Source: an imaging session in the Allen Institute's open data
# A small turn of the eye changes what somatostatin cells prefer

Somatostatin (Sst) interneurons are often described as the averaging cells of visual cortex: they collect excitation from a wide area and hand it back as inhibition. Such cells should care little about exactly where the eye points. The six Sst cells recorded here cared a great deal. When the eye of this head-fixed mouse turned by a few degrees, four of them changed their favourite picture. One eye movement could multiply a response or cut it by more than half from one flash to the next, with the same picture on the screen.

A second influence acted on all six alike. Their responses were about four times larger when the pupil was wide than when it was narrow. Yet neither arousal nor eye movements did much without something to see: in front of a grey screen the cells were almost silent. What fell on the retina seemed to decide which cells responded, and the state of the animal how strongly.

## The circuit and the experiment

Other work has established the outline of the circuit. Sst cells are excited by nearby pyramidal cells and inhibit mainly their dendrites. They exchange inhibition with a second class of interneuron, the VIP cells. They favour high contrast (Millman et al., 2020, eLife) and large stimuli, and are thought to help a pattern in one part of the visual field suppress responses to its neighbours (Adesnik et al., 2012, Nature).

The cells in this session lay 275 micrometres deep in primary visual cortex, around the lower part of layer 2/3, in a five-month-old male mouse. They carried the calcium indicator GCaMP6f and were imaged 31 times a second. They are called A to F here. A response is the percentage by which a cell brightened after a flash, allowing for the fading glow of the flash before; a large constant background makes these percentages underestimates. Calcium signals can miss sparse firing and exaggerate bursts, so a fourfold signal need not mean four times as many spikes.

For an hour, one of eight natural pictures flashed for a quarter of a second every three quarters of a second. The mouse earned water by licking when the picture changed. It knew these pictures from 30 earlier sessions, but this was the first in which flashes were occasionally left out. Five minutes of grey screen came before and after the task, and ten showings of a 30-second film ended the session.

The mouse was eager and imprecise, trying the spout about every five seconds. In the first 50 minutes it detected 99 of 131 changes, but it also licked at 9 of 19 sham changes, so some detections were lucky guesses. Then it all but stopped, detecting one of the last 60. It ran for only 8% of the task, which allows arousal to be seen largely apart from running.

## The cells need something to see

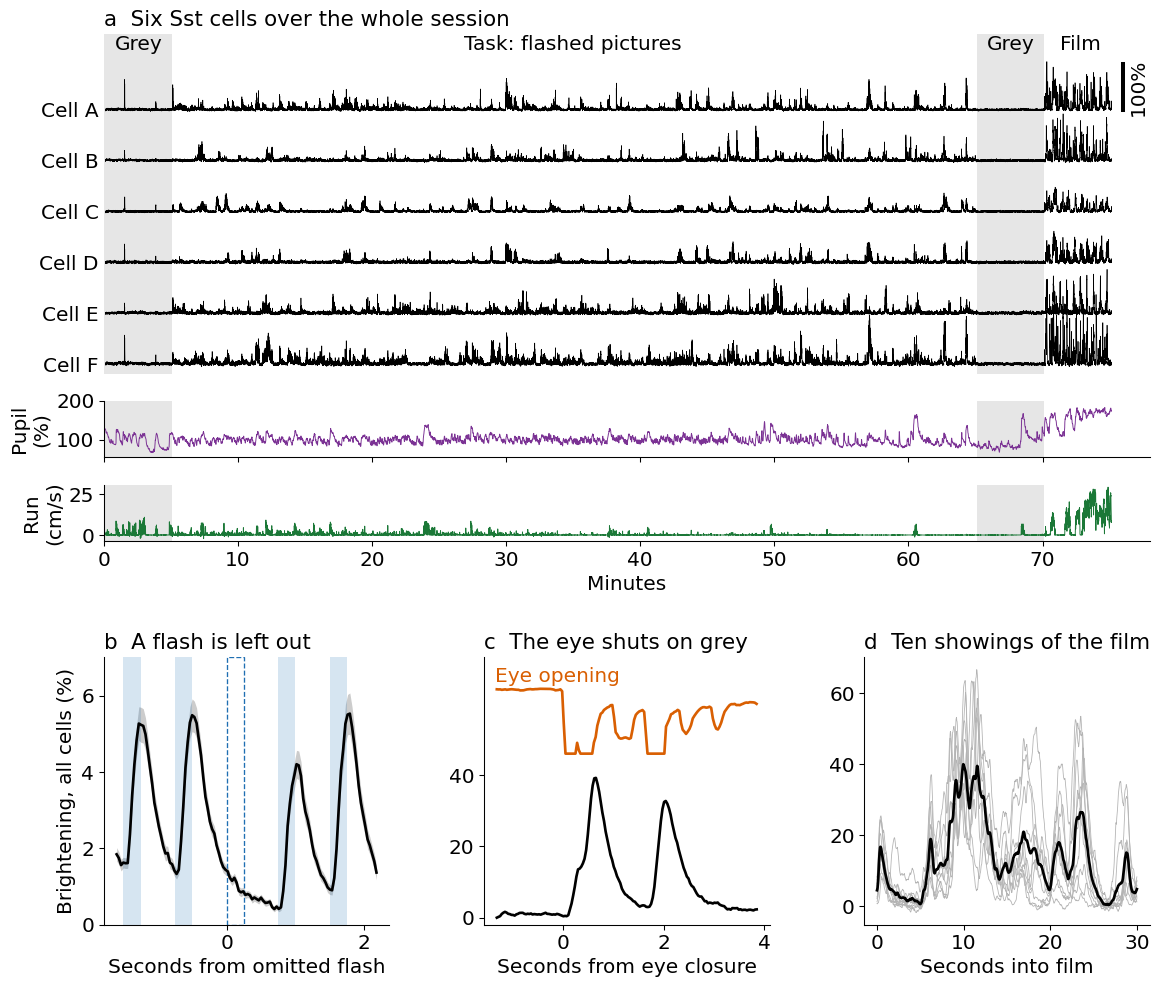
Every cell responded to flashes, and 45 of the 48 combinations of cell and picture gave a reliable response, though often a small one. A cell's best picture drove it 2 to 10 times as strongly as its median picture. The stronger responses began about 75 milliseconds after the picture appeared and peaked at about 260. Timing depended on the picture: responses to picture 5 reached half height at 105 to 115 milliseconds in five cells, and those to picture 8 at 175 to 185 in three. The cells gave no separate response when a picture vanished.

Without pictures, activity collapsed (panel a). In the five grey minutes after the task, no calcium transient was detected in any cell, even during a bout of running with a very wide pupil. Small transients escape detection, but the fluorescence itself was nearly flat too: only cell E glowed faintly, by about 1.5 percentage points, when the pupil widened. Across both grey periods, leaving blinks aside, running raised fluorescence by only about 0.4 points. Rapid eye movements, or saccades, had no measurable effect.

The 172 omitted flashes were met with the same silence (panel b). Detected activity during an omission was 2% of that during an ordinary flash cycle. The next flash evoked 0.83 of the response before the gap, but the 95% interval, 0.68 to 1.04, includes no change. In other mice doing this task, VIP cells ramp up during omissions of familiar pictures (Garrett et al., 2020, eLife). They could be holding Sst cells down, but simple lack of excitation would explain the silence too.

The exceptions are telling. Ten minutes of grey contained just three clear bursts, which brightened the cells by 39%, 32% and 11% on average. They came in two episodes, and in both the eye was shut or covered for longer than a blink (panel c shows the first). Nine briefer closures did little. A lid, or a grooming paw, passing over the eye is a large visual stimulus, so even this apparently spontaneous activity may have been vision. With two episodes, that is a guess.

## Eye position changes which picture a cell prefers

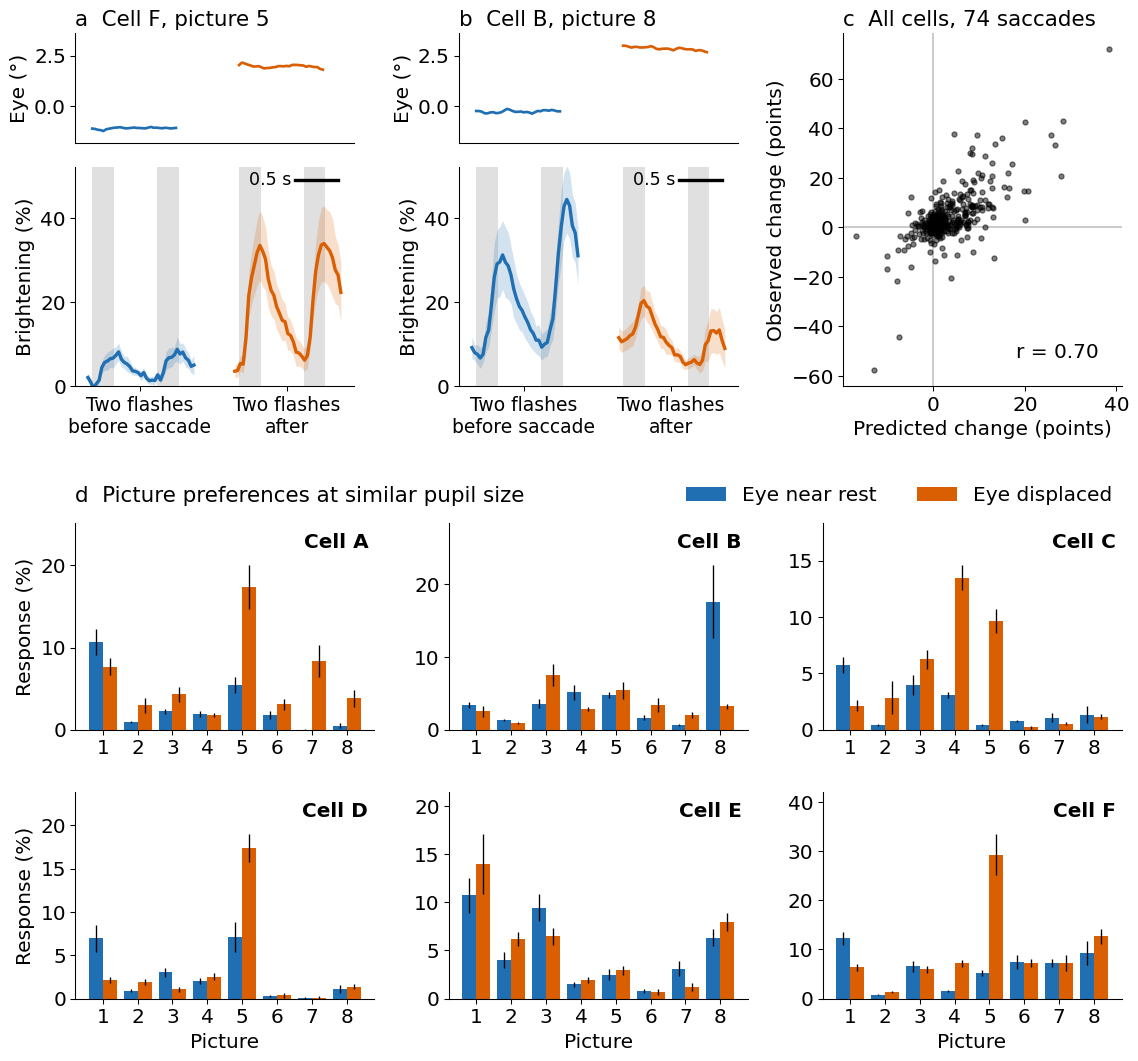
The eye moved in a sawtooth. It made 150 saccades during the task, 126 of them in the same horizontal direction. Their median size was about 4 degrees, judged from the size of the eye in the video; the true angles could be up to twice those given here. After such a jump, the eye slid halfway back in about nine seconds. Two thirds of these jumps fell within half a second of a lick, against 29% expected by chance. The mouse's own behaviour thus kept shifting the picture on its retina.

The cells followed these shifts at once. In the two clearest cases, saccades raised cell F's response to picture 5 from 7% to 28%, with a rise on all 12 occasions (panel a). They lowered cell B's response to picture 8 from 29% to 11%, with a fall on all 10 occasions, although the pupil was widening (panel b). Licking without a saccade raised that response instead. Saccades in the same direction roughly tripled cell B's response to picture 3. A general change in excitability cannot push one cell in opposite directions for two pictures.

The pattern held beyond these examples. There were 74 isolated saccades during which the picture stayed the same. Each cell's dependence on picture, pupil and eye position, measured in other trials, predicted its change across those saccades with a correlation of 0.70 (panel c). Picture and pupil alone reached about 0.3, and treating eye position as a single volume control for all pictures reached 0.41.

The result was a different ranking of the pictures (panel d). Between two eye positions about 4 degrees apart, at similar pupil size, cells A, B, C and F changed favourites. Cell C barely noticed picture 5 with the eye near rest, at 0.4%, but responded at 9.6% with the eye displaced. Cells D and E showed no clear switch. Displaced positions were commoner early in the session, but the same four cells switched when only the second half was considered. Eye position mattered measurably in 21 of the 48 combinations of cell and picture, where chance would give two or three, with displacement raising 14 and lowering 7.

The likeliest mechanism is optical. A saccade slides different edges and textures into the part of the visual field that a cell serves. For so small a slide to matter, the cell's input must be spatially precise, or its threshold must turn small differences in input into large differences in output. This fits a report that Sst cells are more sensitive to the centring of a stimulus than a simple averaging role would suggest (Dipoppa et al., 2018, Neuron). Receptive fields were not mapped here, so the explanation is untested.

A freshly shifted picture may also reach inputs that have not yet adapted to it. Saccades did raise the average response from 5.3% to 8.6%, but the pupil widened with them, and pupil and new position together predicted most of that rise. Eye position predicted less once ten seconds had passed since the last saccade, when the eye had returned much of the way. Even then, the same four cells had different favourites at the two positions, so the effect outlasts the jump itself.

## Arousal multiplies responses about fourfold

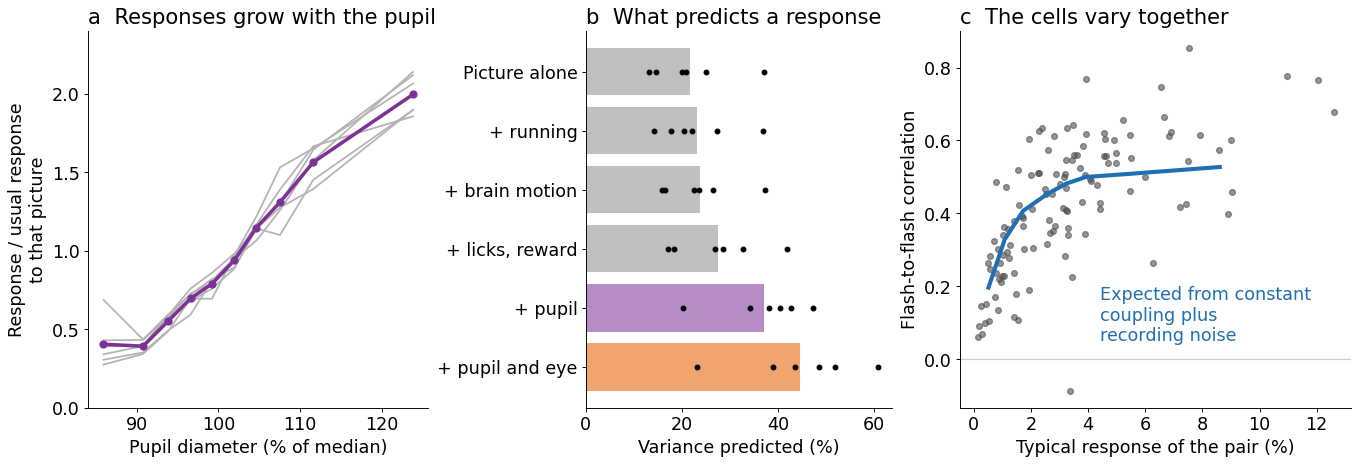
Between the fifth of flashes with the narrowest pupil and the fifth with the widest, pupil diameter grew by 32%. The response to a given picture grew 4.3-fold, and between 2.7-fold and 6.1-fold in individual cells (panel a; grey lines are cells). All 48 combinations of cell and picture increased. Arousal mainly amplified visual input and added little of its own: a wide pupil went with 4.2 points more fluorescence during the task, but only 0.4 points more on the grey screen.

The usual rivals explain little of this. The ratio was 3.7 when the mouse was neither running nor licking, and 4.3 with the eye held to a narrow range of positions. It was 4.2 in the last nine minutes, after the mouse had given up, so it did not require working at the task. It also survived full subtraction of the glow from surrounding tissue. The average response showed no steady drift over the hour.

In trials set aside for testing, picture identity predicted 22% of the flash-to-flash variance in a cell's response (panel b; dots are cells). Adding running or brain motion to the picture raised this to about 24%, and adding licks and rewards instead gave 28%. The pupil raised it to 37%, and pupil and eye position together to 44%. The state of the eye was therefore about as useful as knowing which picture was on the screen.

The amplified signal was also easier to read. From the six responses to a single flash, the picture could be identified 36% of the time with a narrow pupil and 71% with a wide one, where guessing gives one in eight. Much of that gain comes from rising above the noise of the recording: wide-pupil responses shrunk to narrow-pupil size, in the same noise, scored only 48%.

A popular model holds that in active states VIP cells silence Sst cells and so release pyramidal cells. These cells did the opposite. They agree with studies in which running increased Sst responses to visual stimuli (Pakan et al., 2016, eLife; Dipoppa et al., 2018), and they show a similar effect in an animal sitting still. They were quieter on grey than the cells of the second study, most of which became more active with running even then.

Acetylcholine is a plausible cause. Cholinergic and noradrenergic axons in cortex track pupil size (Collins et al., 2023, eLife), and acetylcholine strengthens inhibition through Martinotti cells, a major Sst type (Obermayer et al., 2018, Nature Communications). The cells could equally inherit their gain from pyramidal cells. A wider pupil also admits more light, a contribution this session cannot exclude.

## The build-up after a change follows the mouse's reaction

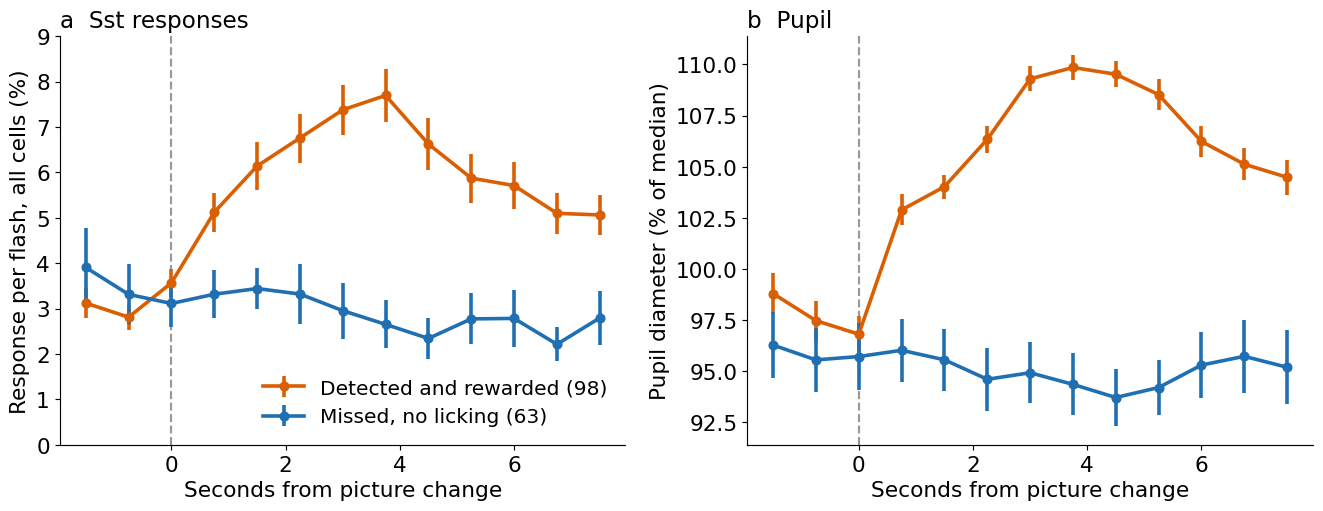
The cells gave little sign of detecting the change that the mouse was paid to find. The first flash of a new picture evoked 1.14 times the response to the last flash of the old one (95% interval 0.97 to 1.36), and only cell F showed a clear increase. While the mouse was working, that first response was the same for detected and missed changes, 3.6% against 3.4%.

Over the following flashes, however, responses grew. This looks like facilitation, a tempting reading because excitatory synapses onto Sst cells are known to strengthen with repeated use. But the growth depended on what the mouse did. After detected changes, the fourth to sixth flashes evoked 2.0 times the first response (interval 1.7 to 2.4), and all six cells increased. The peak came nearly four seconds after the change, as the mouse finished drinking and its pupil stood about 12% wider.

After all missed changes the ratio was 1.3. After the 63 misses with no licking at all it was 0.98 (0.78 to 1.19), although the pictures repeated just as before. Most of those came after the mouse had given up, but the difference was not merely one between the early and late session. Between minutes 30 and 50 of the task, when both outcomes were common, the later flashes evoked 8.0% after detections and 3.9% after misses. Water was not essential either: unrewarded licking brought a briefer rise of about 1.6-fold, again with a widening pupil.

Most of the build-up is therefore probably the arousal gain, set off by acting and drinking. Not all of it is accounted for. The second to sixth flashes still ran 14 to 28% above what pupil and eye position predicted. This could be modest true facilitation, or arousal that the sluggish pupil reports late. Either way, these cells were most active after the decision had been made.

## The cells fluctuate together

Responses to repeats of one picture varied enormously, and the cells varied together. The strongest tenth of flashes carried 37% of the summed response. With the average effect of each picture removed, all 15 pairs of cells were positively correlated, at 0.43 on average (range 0.29 to 0.64). Traces shifted in time gave zero, and full subtraction of the surrounding glow left 0.38. The shared fluctuation lasted several seconds and had nearly gone after twelve.

The correlation was easiest to see when the cells were driven (panel c of the arousal figure, where each dot is one pair viewing one picture). It averaged 0.57 for pictures that drove a pair well, 0.27 for weak pictures, 0.09 during omissions and zero on the final grey screen. But silent cells offer nothing to correlate, and recording noise swamps small signals. With that noise allowed for, the coupling was between 0.5 and 0.6 for weak and strong pictures alike.

The six cells showed no sign of forming subgroups. Taken picture by picture, pairs averaged between 0.32 and 0.56, and neither similar preferences nor distance predicted which were tighter. Cells A and F, on opposite sides of the imaged field, were as closely coupled as neighbours. This is what one fluctuating gain, applied to all six, would produce.

Pupil and eye position accounted for a little over a third of the shared variation, and what remained still correlated at 0.37. It could be arousal that the pupil tracks poorly, or common input from a fluctuating group of pyramidal cells. The electrical junctions known to link Sst cells could contribute as well.

## The film shows how much the cells had in reserve

The film drove all six cells far harder than the task (first figure, panels a and d). Average brightening was 12.7%, against 2.3% over the task hour. Cells were more than 5% above baseline for 51% of the film and 14% of the task. Each followed the film repeatably, with correlations between showings of 0.44 to 0.76.

The mouse was also transformed. It ran for two thirds of the film, and its pupil was about 60% wider than in the task. The activity did not require running, though. The strongest showing, the second, gave 25% with the mouse running about half the time. But the third, watched without moving, gave 13.0%, while the last four, with the fastest running and widest pupil, gave 8 to 12%. During the film's least effective scenes the cells fell to about 1% even as the mouse ran.

In the 44 seconds of film when the pupil was of a size also seen in the task, the film's advantage shrank from more than fivefold to about 2.5-fold. Since the task showed a picture only a third of the time, arousal and continuous stimulation may be enough to explain the difference. A preference for motion or novelty could also contribute; neither was tested.

## What this session adds

These are six cells in one mouse on one day, and they were probably among the more active Sst cells in the field. Neither their inputs nor their targets were recorded, so every mechanism above is an inference.

Within those limits, these cells showed almost no background activity that calcium could reveal. They responded to particular pictures at particular eye positions, with a strength set largely by arousal and by a shared fluctuation of unknown origin. Two properties that might have been taken as fixed features of an Sst cell, its favourite picture and its growing response to repetition, depended here on what the animal was doing. If their output follows their calcium, the dendrites they contact receive a different pattern of inhibition after a small glance, and a stronger one for several seconds after a reward.

